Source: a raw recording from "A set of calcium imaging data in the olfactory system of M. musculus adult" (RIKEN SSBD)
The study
The authors use in vivo two-photon GCaMP imaging at several levels of the adult mouse olfactory system, from sensory neurons to mitral/tufted cells, to compare activity during nasal airflow (natural breathing, artificial sniffing or continuous flow) and during odors at several dilutions.

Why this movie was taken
It is one recording of that collection, at the level of mitral/tufted cell bodies in the olfactory bulb, with GCaMP6f (brighter when calcium rises). The odor is amyl acetate, inferred from the file label 'Aa'. Dilution, airflow condition and stimulus times are unknown. Both panels show the same 509 x 24 µm strip, 0.66 µm per displayed pixel. Top: fluorescence in gray, fixed contrast, lightly smoothed. Bottom: dF/F against the mean of 20-25 s, blurred: black no change, red to yellow to white increases, blue to cyan decreases. Frames are 0.106 s apart, each the mean of 3 scans, from 20.0 to 69.9 s of a 70 s recording. The first 20 s are not shown, and whether the baseline is free of stimulus is unknown. Motion and bleaching are not corrected.

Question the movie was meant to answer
Does fluorescence in the mitral/tufted cell body strip change during an amyl acetate recording, and if so where, when and in which direction?

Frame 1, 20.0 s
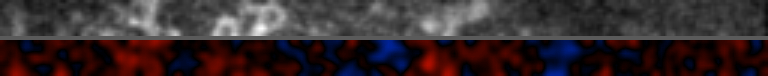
Mitral and tufted cells are the output neurons of the olfactory bulb, and this thin strip crosses a layer of their cell bodies. Each normally sends its main dendrite to one glomerulus, where axons of sensory neurons sharing one odorant receptor release glutamate. Spiking then opens voltage-gated calcium channels, and GCaMP6f in the soma brightens. Periglomerular and granule cells inhibit the same neurons, so an odor can excite some and silence others. Airflow matters too, because it carries odor to the epithelium and can itself drive mechanosensitive sensory neurons. The recording asks which cells change during an amyl acetate trial, and in which direction.

At 20.0 s the strip shows no organized response. A cluster of somata appears as bright rings with dark centers, as expected when GCaMP fills cytoplasm but is excluded from the nucleus; other bright patches are probably somata or dendrites cut at other depths. Resting brightness reflects indicator expression and focus as well as calcium, so the dim stretch need not be inactive. Weak increases and decreases lie intermixed and mostly do not follow cell outlines, which suggests noise, perhaps with some spontaneous or breathing-linked activity. This frame also belongs to the baseline window, which may not be stimulus-free.

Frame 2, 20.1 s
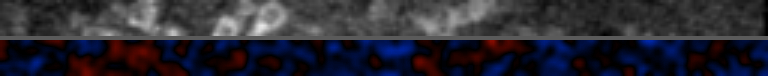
The mitral and tufted cells show no identifiable response over this tenth of a second. The weak increases and decreases have rearranged. Overall, the strip tips slightly toward decreases, but no soma brightens or dims as a unit. The increase beside the bright patch near mid-strip has already weakened and shifted. In other neurons, GCaMP6f signals usually take a few hundred milliseconds to decay after a burst, so a patch that fades or changes sign between neighboring frames is more likely photon noise or slight tissue movement than calcium being cleared from a cell.

The ringed somata look a little crisper but have not measurably moved within the plane: any shift is about 0.2 µm or less. Pulse or breathing could still tip the tissue slightly in depth, and at bright cell edges even that can mimic a calcium change. A weak increase persists around the bright structures on the other side of the ringed cluster, but two frames cannot separate ongoing activity from chance.

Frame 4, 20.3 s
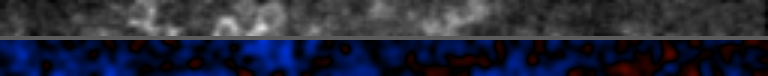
The mitral and tufted cells still show no clear odor response, but they dip together. Fluorescence fell by about 5% along almost the whole strip at 20.2 s. By 20.3 s the far, dim stretch had recovered to near baseline in mixed weak increases and decreases, while the ringed somata and tissue beside them stayed low. Because the dip spans half a millimeter and includes tissue without distinct somata, it is not local inhibition of a few cells; a shared pause in excitatory input, a small movement in depth or a brightness fluctuation could each produce it.

The ringed somata do not slide within the plane: the cluster stays in place to within about 0.3 µm, so sideways movement cannot explain the dip. The larger ring falls furthest, by about 13%, and recovers later than the dim stretch. That difference in timing hints at real calcium changes, but one frame is not good evidence that this neuron was silenced. The weak increase on the other side of the cluster was gone by 20.2 s, so sustained activity there now looks unlikely.

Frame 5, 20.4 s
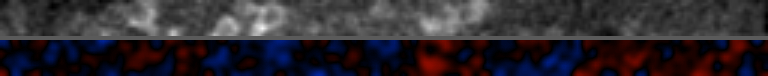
The mitral and tufted cells have mostly come back from the dip rather than begun an odor response. The ringed somata are close to baseline again, about 5% below it, while the far, dim stretch already leans toward weak increases of about 3%. The rings therefore trail the rest of the tissue, dipping later and recovering later. A single jolt of the focal plane could affect structures at different depths unequally, but a lag between cells also fits excitatory input that rises and falls together across the strip and reaches individual neurons at slightly different times. The two cannot be separated yet.

The one local candidate is the bright structure near mid-strip, where one side rises about 10% above baseline and stands out more clearly. A brief burst there is possible, since GCaMP6f can brighten within one frame, but a small change in focus at a bright edge would look the same. Calcium from a burst should fade over several frames and stay with that structure; a signal gone by the next frame would favor movement or noise.

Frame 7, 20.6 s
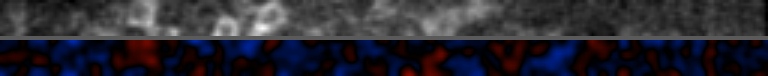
The mitral and tufted cells rise slightly together and fall back, still without a clear odor response. At 20.5 s weak increases spread over much of the strip, including the dim far stretch; by 20.6 s that stretch is mixed again. Coming about 0.3 s after the earlier dip, this could be part of a breathing or sniff cycle, acting through sniff-locked input to the bulb or through tissue movement, but one swing cannot establish a rhythm.

The mid-strip candidate peaked at 20.5 s, about 13% above baseline, then shrank to a small remnant. It therefore outlasted a single frame, yet its rise and fall with the surrounding tissue weakens the case for a local burst. The bright structure on the other side of the ringed cluster does the same, peaking near 11% and falling to about 5%, so it is no better a candidate. The ringed somata join the rise too, climbing from their low point at 20.3 s back to about baseline. The swing therefore belongs to the whole sampled tissue rather than to a selected set of neurons.

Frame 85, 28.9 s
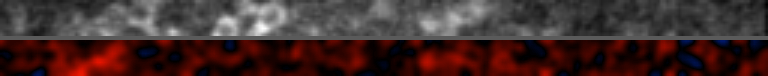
The mitral and tufted cells now swing between a raised state and near-baseline, without an odor-like rise. Weak-to-moderate increases cover most of the strip at 28.3 s, give way to mixed values by 28.6-28.7 s and return by about 28.8-28.9 s. The swing has run at 0.60 s per cycle since the start, with almost no drift in timing. Freely breathing mice sniff faster in another study, about every 0.4 s under anesthesia and 0.3 s awake [PMC7378796], so such a steady, slow beat suggests paced artificial sniffing, though very regular breathing is possible. Airflow alone can lock sensory neurons to its rhythm, partly through mechanosensation [PMC7378796], and would drive the output cells together.

The somata do not swing quite in step: the two rings trail mid-strip by 0.07-0.09 s. In-plane movement is only a fraction of a micrometer, so sniff-locked calcium is the likelier source, with movement in depth not excluded. The increase is strongest beside the ringed cluster, where an arched, dark-centered profile, probably a soma, is easier to see; it rises and falls with the rest. A patch in the dim stretch runs against the rest, brightening as the others fall. It could be a neuron with another sniff phase or one suppressed by airflow, or a structure moving into focus.

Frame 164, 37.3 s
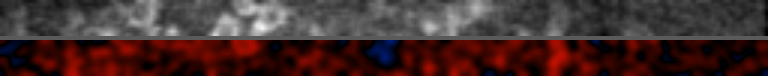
The mitral and tufted cells still show no strip-wide odor response, but one site in the dim stretch behaves differently from the rest. Most of the tissue swings from weak increases at 36.7 s to mostly decreases around 37.0-37.1 s, then back to increases by 37.3 s. This is the same 0.60 s beat, still keeping time, so the paced or sniff-locked drive continues unchanged. Because the ringed somata and the area beside them join the swing, the strong increase there at 28.9 s looks less like lasting odor-driven firing.

By contrast, a narrow band in the dim stretch stays about 10-15% above baseline throughout this cycle, even as its surroundings fall. It has crept up over many seconds rather than switching on, and its small swings tend to oppose those of the other tissue. A faint profile is visible there, perhaps a dendrite or weakly labeled soma. Slowly rising firing could explain this, and GCaMP6f's decay would help bridge the gaps between sniffs. Slow drift bringing the structure into focus, or shifting the dark area beside it, could too. Without stimulus times, neither can be tied to amyl acetate.

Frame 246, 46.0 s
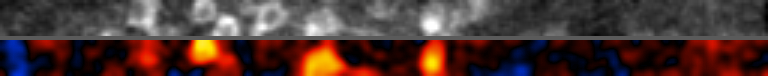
The bulb switches into an odor-like response at about 43.4 s, after the strip had slipped slightly below baseline near 40 s. Within half a second nearly all the tissue brightens, including the dim stretch, which gains about 20%; probably many processes receive input at once. Three structures jump further: the smaller ringed soma, the bright structure beyond the cluster and the mid-strip one are near +45-50% by 44.0 s. Two somata follow another course. One lies beside the smaller ring and was hard to see at rest; the other lies between the larger ring and mid-strip. Both step up by about 20%, sag near 44.3 s, then climb to about +63% and +48% by 46.0 s. Glomeruli responsive to amyl acetate are probably driving them, with early inhibition or slowly building excitation delaying the second pair.

The larger ring stays within about 10% of baseline, so a simple focus shift is unlikely. The early cells crest together near 45.7 s, just as the soma beside the smaller ring reaches a trough, which suggests different sniff phases. At the end beyond the cluster, signal falls about 10% and its 0.60 s swing flattens, as odor-evoked inhibition of an airflow-driven cell would look. The band in the dim stretch no longer stands out.

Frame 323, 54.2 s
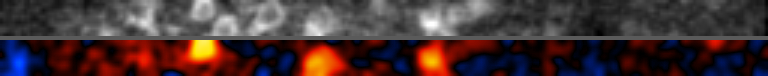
The same mitral and tufted cells hold raised calcium throughout, but they adapt at different rates and the response grows more selective. The soma beside the smaller ring becomes the strongest responder, peaking about 90% above baseline near 49.4 s and still around 75% at 52-54 s. The soma between the larger ring and mid-strip peaks near 57% around 47.7 s. The early cells fade sooner: mid-strip halves from its peak of about 55%, and the smaller ring and the structure beyond the cluster sink to about 10%. The dim stretch returns to baseline and the larger ring drops slightly below it. Strong glomerular input to a few cells, with receptor adaptation or inhibition trimming the rest, would fit.

Each sniff now separates two groups. Mid-strip, the smaller ring and the structure beyond the cluster crest together, while the two slow somata crest about 0.22 s later, cycle after cycle, although all shared nearly one phase before the response. The mid-strip trough at 53.9 s falls at the slow cells' crest. In anesthetized mice, mitral cells fire later in the sniff than tufted cells [PMC7378796], so the slow pair may be mitral, but latency alone does not identify cell type [PMC6597857]. At the strip's end, signal stays 15-17% low with its swing halved, as lasting inhibition would look.

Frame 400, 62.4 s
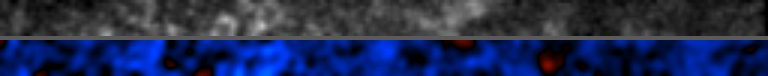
The responding mitral and tufted cells switch off in two steps, a pattern that suggests odor ended near 55 s. The smaller ringed soma and the bright structure beyond the cluster fall first: from about 55.0 s they drop through baseline within half a second and settle 20-25% below it. Their neighbor, the strongest responder, still holds about +60% at 56 s, so focus loss is unlikely. At the strip's end, signal that had been held low recovers over the next second or so and its 0.60 s swing returns, as if inhibition had lifted. This mirror-image change resembles odor-offset responses reported in the mouse bulb, where excited units become suppressed and suppressed ones rebound [PMC13066794]. Granule-cell inhibition or intrinsic after-hyperpolarization could silence the early cells.

The mid-strip cell fades to baseline by about 58-59 s. The two slow somata decline from about 57 s and reach it only near 60.5 s, so their calcium outlasts the early cells' by about 5 s. By 62.4 s most of the strip lies about 10% low, more around the larger ring, and all responders are near or below baseline while the swing continues. Bleaching or slight drift may add to this general dimming, whereas the early cells' abrupt fall needs a local cause. A narrow profile in the dim stretch stays near or slightly above baseline.

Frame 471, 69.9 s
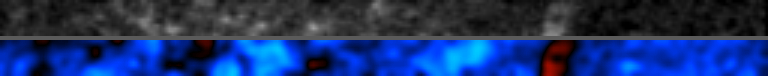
The mitral and tufted cells first regain their sniff-locked resting activity, then lose it abruptly. From 62.4 to 66.8 s the suppressed early cells climb back; the smaller ringed soma reaches about 15% above baseline, and the 0.60 s swing runs through most of the strip. Such recovery shows that the earlier decrease was not simply bleaching. At about 67.0 s the swing stops, and fluorescence falls with a time constant near 0.4 s to about 18% below baseline across the strip, 25-35% below in the larger ring, the smaller ring, mid-strip and the structure beyond the cluster. The likely cause is that paced airflow, or breathing, stopped, removing drive that had kept calcium up; the decay is about what GCaMP6f would show when firing falls.

Several small bright structures stay within about a micrometer of their places while the somata fade, so a large shift of plane is unlikely, although a smaller change in depth at the stop is not excluded. The band in the dim stretch rises to about 10-15% as the rest falls. It may belong to a cell or dendrite that airflow had suppressed, or lie slightly deeper or shallower. Near 69.3 s the dark-centered soma that gave the strongest odor response brightens briefly, together weakly with the slow soma near mid-strip, and both fade by 69.9 s; late spontaneous firing is possible.

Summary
Mitral and tufted cells receive glutamate from olfactory sensory neurons in their glomeruli, and firing lets in calcium that brightens GCaMP6f. From 20 to 43 s the strip swings by several percent every 0.60 s, too regularly for ordinary breathing, so airflow was probably paced. The somata are not quite in step, which favors sniff-locked calcium over movement alone.

At about 43.4 s nearly the whole strip brightens. Three structures jump within half a second: the smaller ringed soma, the bright structure beyond the cluster and the mid-strip one. Two somata, one beside the smaller ring and one between the larger ring and mid-strip, step up weakly, sag, then climb to +90% and +57% at about 49 and 48 s. In each sniff they crest about 0.22 s after the early cells.

Near 55 s the smaller ring and the structure beyond the cluster fall abruptly to 20-25% below baseline, while the inhibited end of the strip recovers. The two slow somata decay until about 60.5 s. The suppressed cells recover by 66.8 s. At 67.0 s the rhythm stops and most tissue dims within about a second, probably because airflow stopped.

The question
Yes: fluorescence changes in both directions. Five sites increase: three early ones from about 43.5 s and two slow ones that build from about 44.6 s. The larger ringed soma stays within about 10% of baseline during the response and drifts lower later. A decrease of 15-17% occupies the strip's end from soon after 44 s until about 55 s, with a weakened swing. Two early responders go below baseline after 55 s.

The common timing of onset, decrease and offset suggests a stimulus from about 43 to 55 s, though no stimulus record confirms it. The late strip-wide decrease follows loss of the 0.60 s rhythm and should not be counted as an odor response. Small changes in depth and some bleaching remain possible. Without a no-odor control, attribution to amyl acetate is an inference.

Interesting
1. Fast and slow responders prefer different sniff phases only once the response begins; before it they share nearly one phase. Mitral cells fire later in the sniff than tufted cells in anesthetized mice [PMC7378796], so the groups may be tufted and mitral, but latency alone does not identify the type [PMC6597857]. I am confident of the timing, not the identity. A depth stack with recorded sniffs would test this.

2. Offset mirrors the response: two excited cells become suppressed as an inhibited region recovers. Similar inverted offset responses are reported in mouse bulb glomeruli [PMC13066794]. Granule-cell inhibition, intrinsic after-hyperpolarization or airflow changes could cause this here. Confidence is moderate from one trial; repeated trials with valve times and blank air would help.

3. Resting fluorescence seems to include airflow-driven calcium, since it collapses with a time constant near 0.4 s when the rhythm ends. Movement could end at the same moment, and the band's opposite change is unexplained. Stopping airflow without odor, with a calcium-insensitive red marker, would separate these.

